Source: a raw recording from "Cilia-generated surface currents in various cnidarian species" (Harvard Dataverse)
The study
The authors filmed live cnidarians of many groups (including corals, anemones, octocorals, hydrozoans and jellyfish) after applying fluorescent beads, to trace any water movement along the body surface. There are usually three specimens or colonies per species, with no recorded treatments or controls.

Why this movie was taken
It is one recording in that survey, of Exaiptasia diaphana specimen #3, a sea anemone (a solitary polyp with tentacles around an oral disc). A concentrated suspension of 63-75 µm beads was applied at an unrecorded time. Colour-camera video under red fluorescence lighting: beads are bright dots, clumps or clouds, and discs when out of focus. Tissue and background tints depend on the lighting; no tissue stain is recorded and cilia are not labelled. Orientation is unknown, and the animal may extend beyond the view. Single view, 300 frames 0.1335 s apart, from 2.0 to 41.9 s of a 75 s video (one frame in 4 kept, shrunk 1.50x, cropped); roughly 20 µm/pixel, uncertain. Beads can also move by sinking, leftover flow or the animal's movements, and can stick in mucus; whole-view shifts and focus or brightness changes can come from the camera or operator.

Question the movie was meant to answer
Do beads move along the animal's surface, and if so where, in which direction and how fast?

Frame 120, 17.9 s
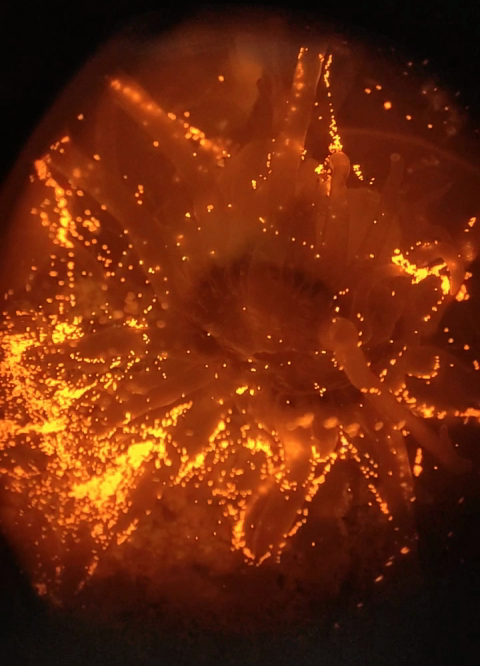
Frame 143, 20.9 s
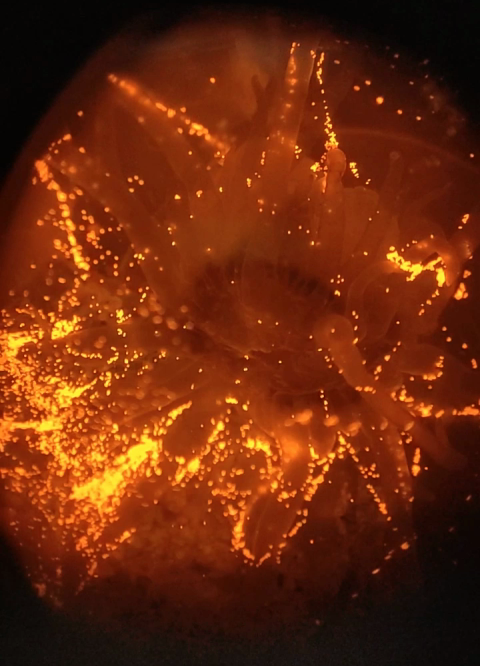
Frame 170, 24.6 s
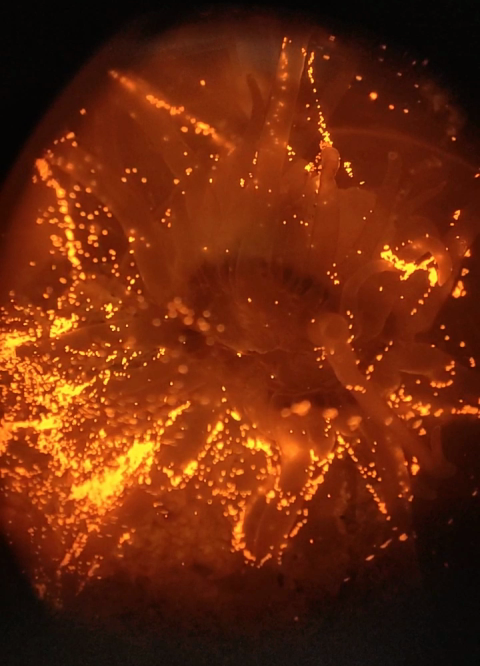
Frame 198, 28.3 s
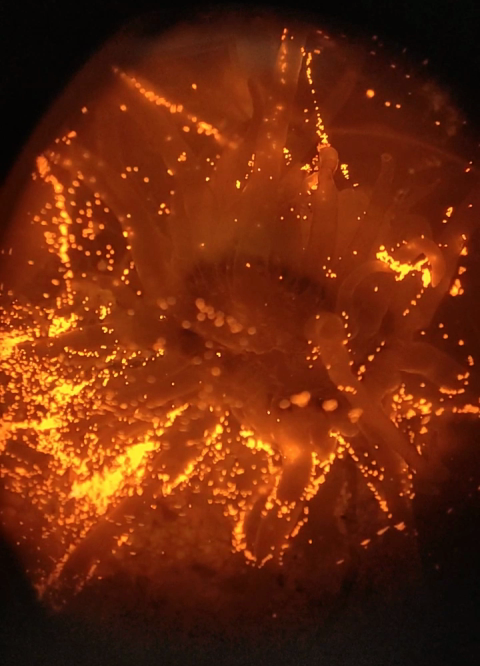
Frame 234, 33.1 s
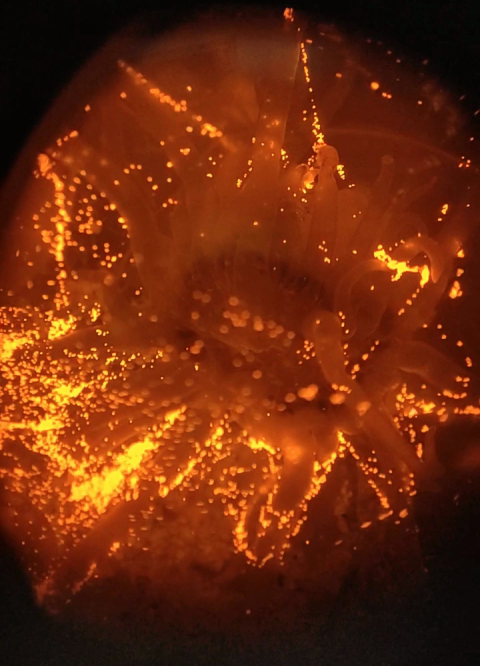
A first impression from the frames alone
Suspended and surface beads travel in opposite directions, and the suspended population grows. Seen: blurred beads are few around 14 s, form a group over the fold by 28 s and are spread over much of the disc by 36-42 s, while some sharp beads below move the other way. Inference: beads carried outward may be lofted near the tentacles and returned above the disc, forming a recirculating cell that exposes the polyp repeatedly to the same particles. A separate ambient current carrying leftover suspension is at least as plausible, because the stream crosses the disc one way without visible landing. What is new to test is the source of these beads.

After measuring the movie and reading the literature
Drifting beads cross the anemone against its surface flow
While sharp beads on the anemone's disc stream outward from the centre, a later front of out-of-focus beads drifts across the left and middle of the disc from left to right; the movies do not show whether this is a return loop made by the animal or ordinary drifting water.

What cannot be settled comes first: no arrest, empty-dish or side-view movie exists here, and the origin of the blurred beads is hidden where the mats are dense. The cause of the overhead stream is therefore untested.

The first reader's observation is right in this movie. Sharp beads radiate outward from near the disc centre while blurred beads travel left to right: 57 of 61 of the smallest disc tracks go left and 14 of 15 of the largest go right, with intermediate sizes mixed. Median stream speed is 1.04 px/frame, roughly 0.16 mm/s. Focus, averaging or camera drift cannot produce two opposite motions in the same frames. Cropping does matter: it hides what lies left of the view, and the excerpt's end cuts off 43 of 82 stream tracks.

The growth is also real over the disc, from 0 to 26 rightward tracks per 50 frames, but kymographs show a front arriving from the left. It is not evidence that more and more beads leave the surface.

Some beads enter at the left image edge: 7 crossings in a band where 89-94% of injected test beads are recovered. Others first appear in or beside the mats, where recovery is too poor to separate lift-off from passage. No clean lift-off was seen.

The shape of the stream gives mixed evidence. Against a simple cell, it does not stop at the centre, and no inflow from the right is seen. Against plain drift, it speeds up and converges sideways in both recordings. Few tracks go past x340 (2 of 82, 4 of 63), so the decisive side is hardly sampled.

Movie #2 repeats the stream but appears to be the same animal (registration 0.39 against 0.11-0.14 for controls); #1 lacks it. The claim therefore covers one animal, in two recordings.

My preference is slow vessel-scale drift above an outward surface flow, about 55%; a polyp-driven loop is about 30%. The height of the blurred beads and the ciliary cause of the surface flow are inferred.

The nearest paper is the source, PMC13111671, which describes outward currents in this species; I found no overhead counter-stream in what I read. Ciliary vortices beneath ambient flow are known in corals and ciliary circulation in black corals. The practical point is that pooling tracks from one view could mix two flows (inference).

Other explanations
1. Recirculating cell made by the polyp: about 30%. For: continuity requires inflow above an outward flow; the acceleration and sideways convergence; many blurred beads first visible in or beside the left mats; return after exit in #2. Against: no stop or turn at the centre, no counterpart seen from the right, no sharp bead cleanly seen lifting; the one suggestive reversing track, (112,422) to (94,412) to (156,390), lies in crowded mat and may be a linking error. Mats hide the source: injected beads are recovered 7-33% at x12-30 in band y390-440 and 17-33% in y350-390 of #3.
2. Beads still sinking from the application and carried by leftover flow: about 10%. For: suspension pipetted 1-5 mm above the animal in 1-2 cm of water. Against: blur does not shrink steadily during the crossing.
3. Beads inside the transparent body cavity: about 3%. Against: some tracks start at the image edge and cross gaps between tentacles unbroken.
4. Focus change or camera motion: about 2%. Against: sharp and blurred beads coexist in the same frames and move oppositely.

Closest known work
Nearest opened: PMC13111671 (parts), same species and dataset, outward surface current; an overhead stream of opposite direction was not found in what I read, and is all that is left as new, in one animal. PMC7200650 (passages): in the coral Porites lutea, ciliary vortices 200-500 um wide lie under plane-parallel ambient flow, and flow is laminar throughout when cilia are arrested. Same: a near-surface ciliary layer under an independent stream. Differs: coral, imposed flow, light sheet, arrest control. PMC13319206 (passages): black-coral polyps move water toward the mouth and then laterally, with vortices. Same kind of ciliary circulation; differs in species and smaller scale. PMC12377810 (abstract only): pulsating corals' ejected flow is balanced by flow toward the polyp; driven by muscle.

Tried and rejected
First blur detectors missed most blurred beads or mixed them with sharp ones; replaced by a size-measured detector and temporal high-pass tracking. My first reading, that the stream is uniform and does not converge, was rejected by a check. Column-by-column crossing counts as a source test: injected beads show good recovery at the upper left edge but poor recovery in the mat bands, and also dips at x75-130 of the upper band (0-0.7), so increases with x cannot be read as lofting. Reversing tracks as lofting: mostly curved surface paths. Blur as a height proxy: no trend. Inflow in #1: a minority, 55 of about 766 tracks, mostly early and on the left and lower sides.

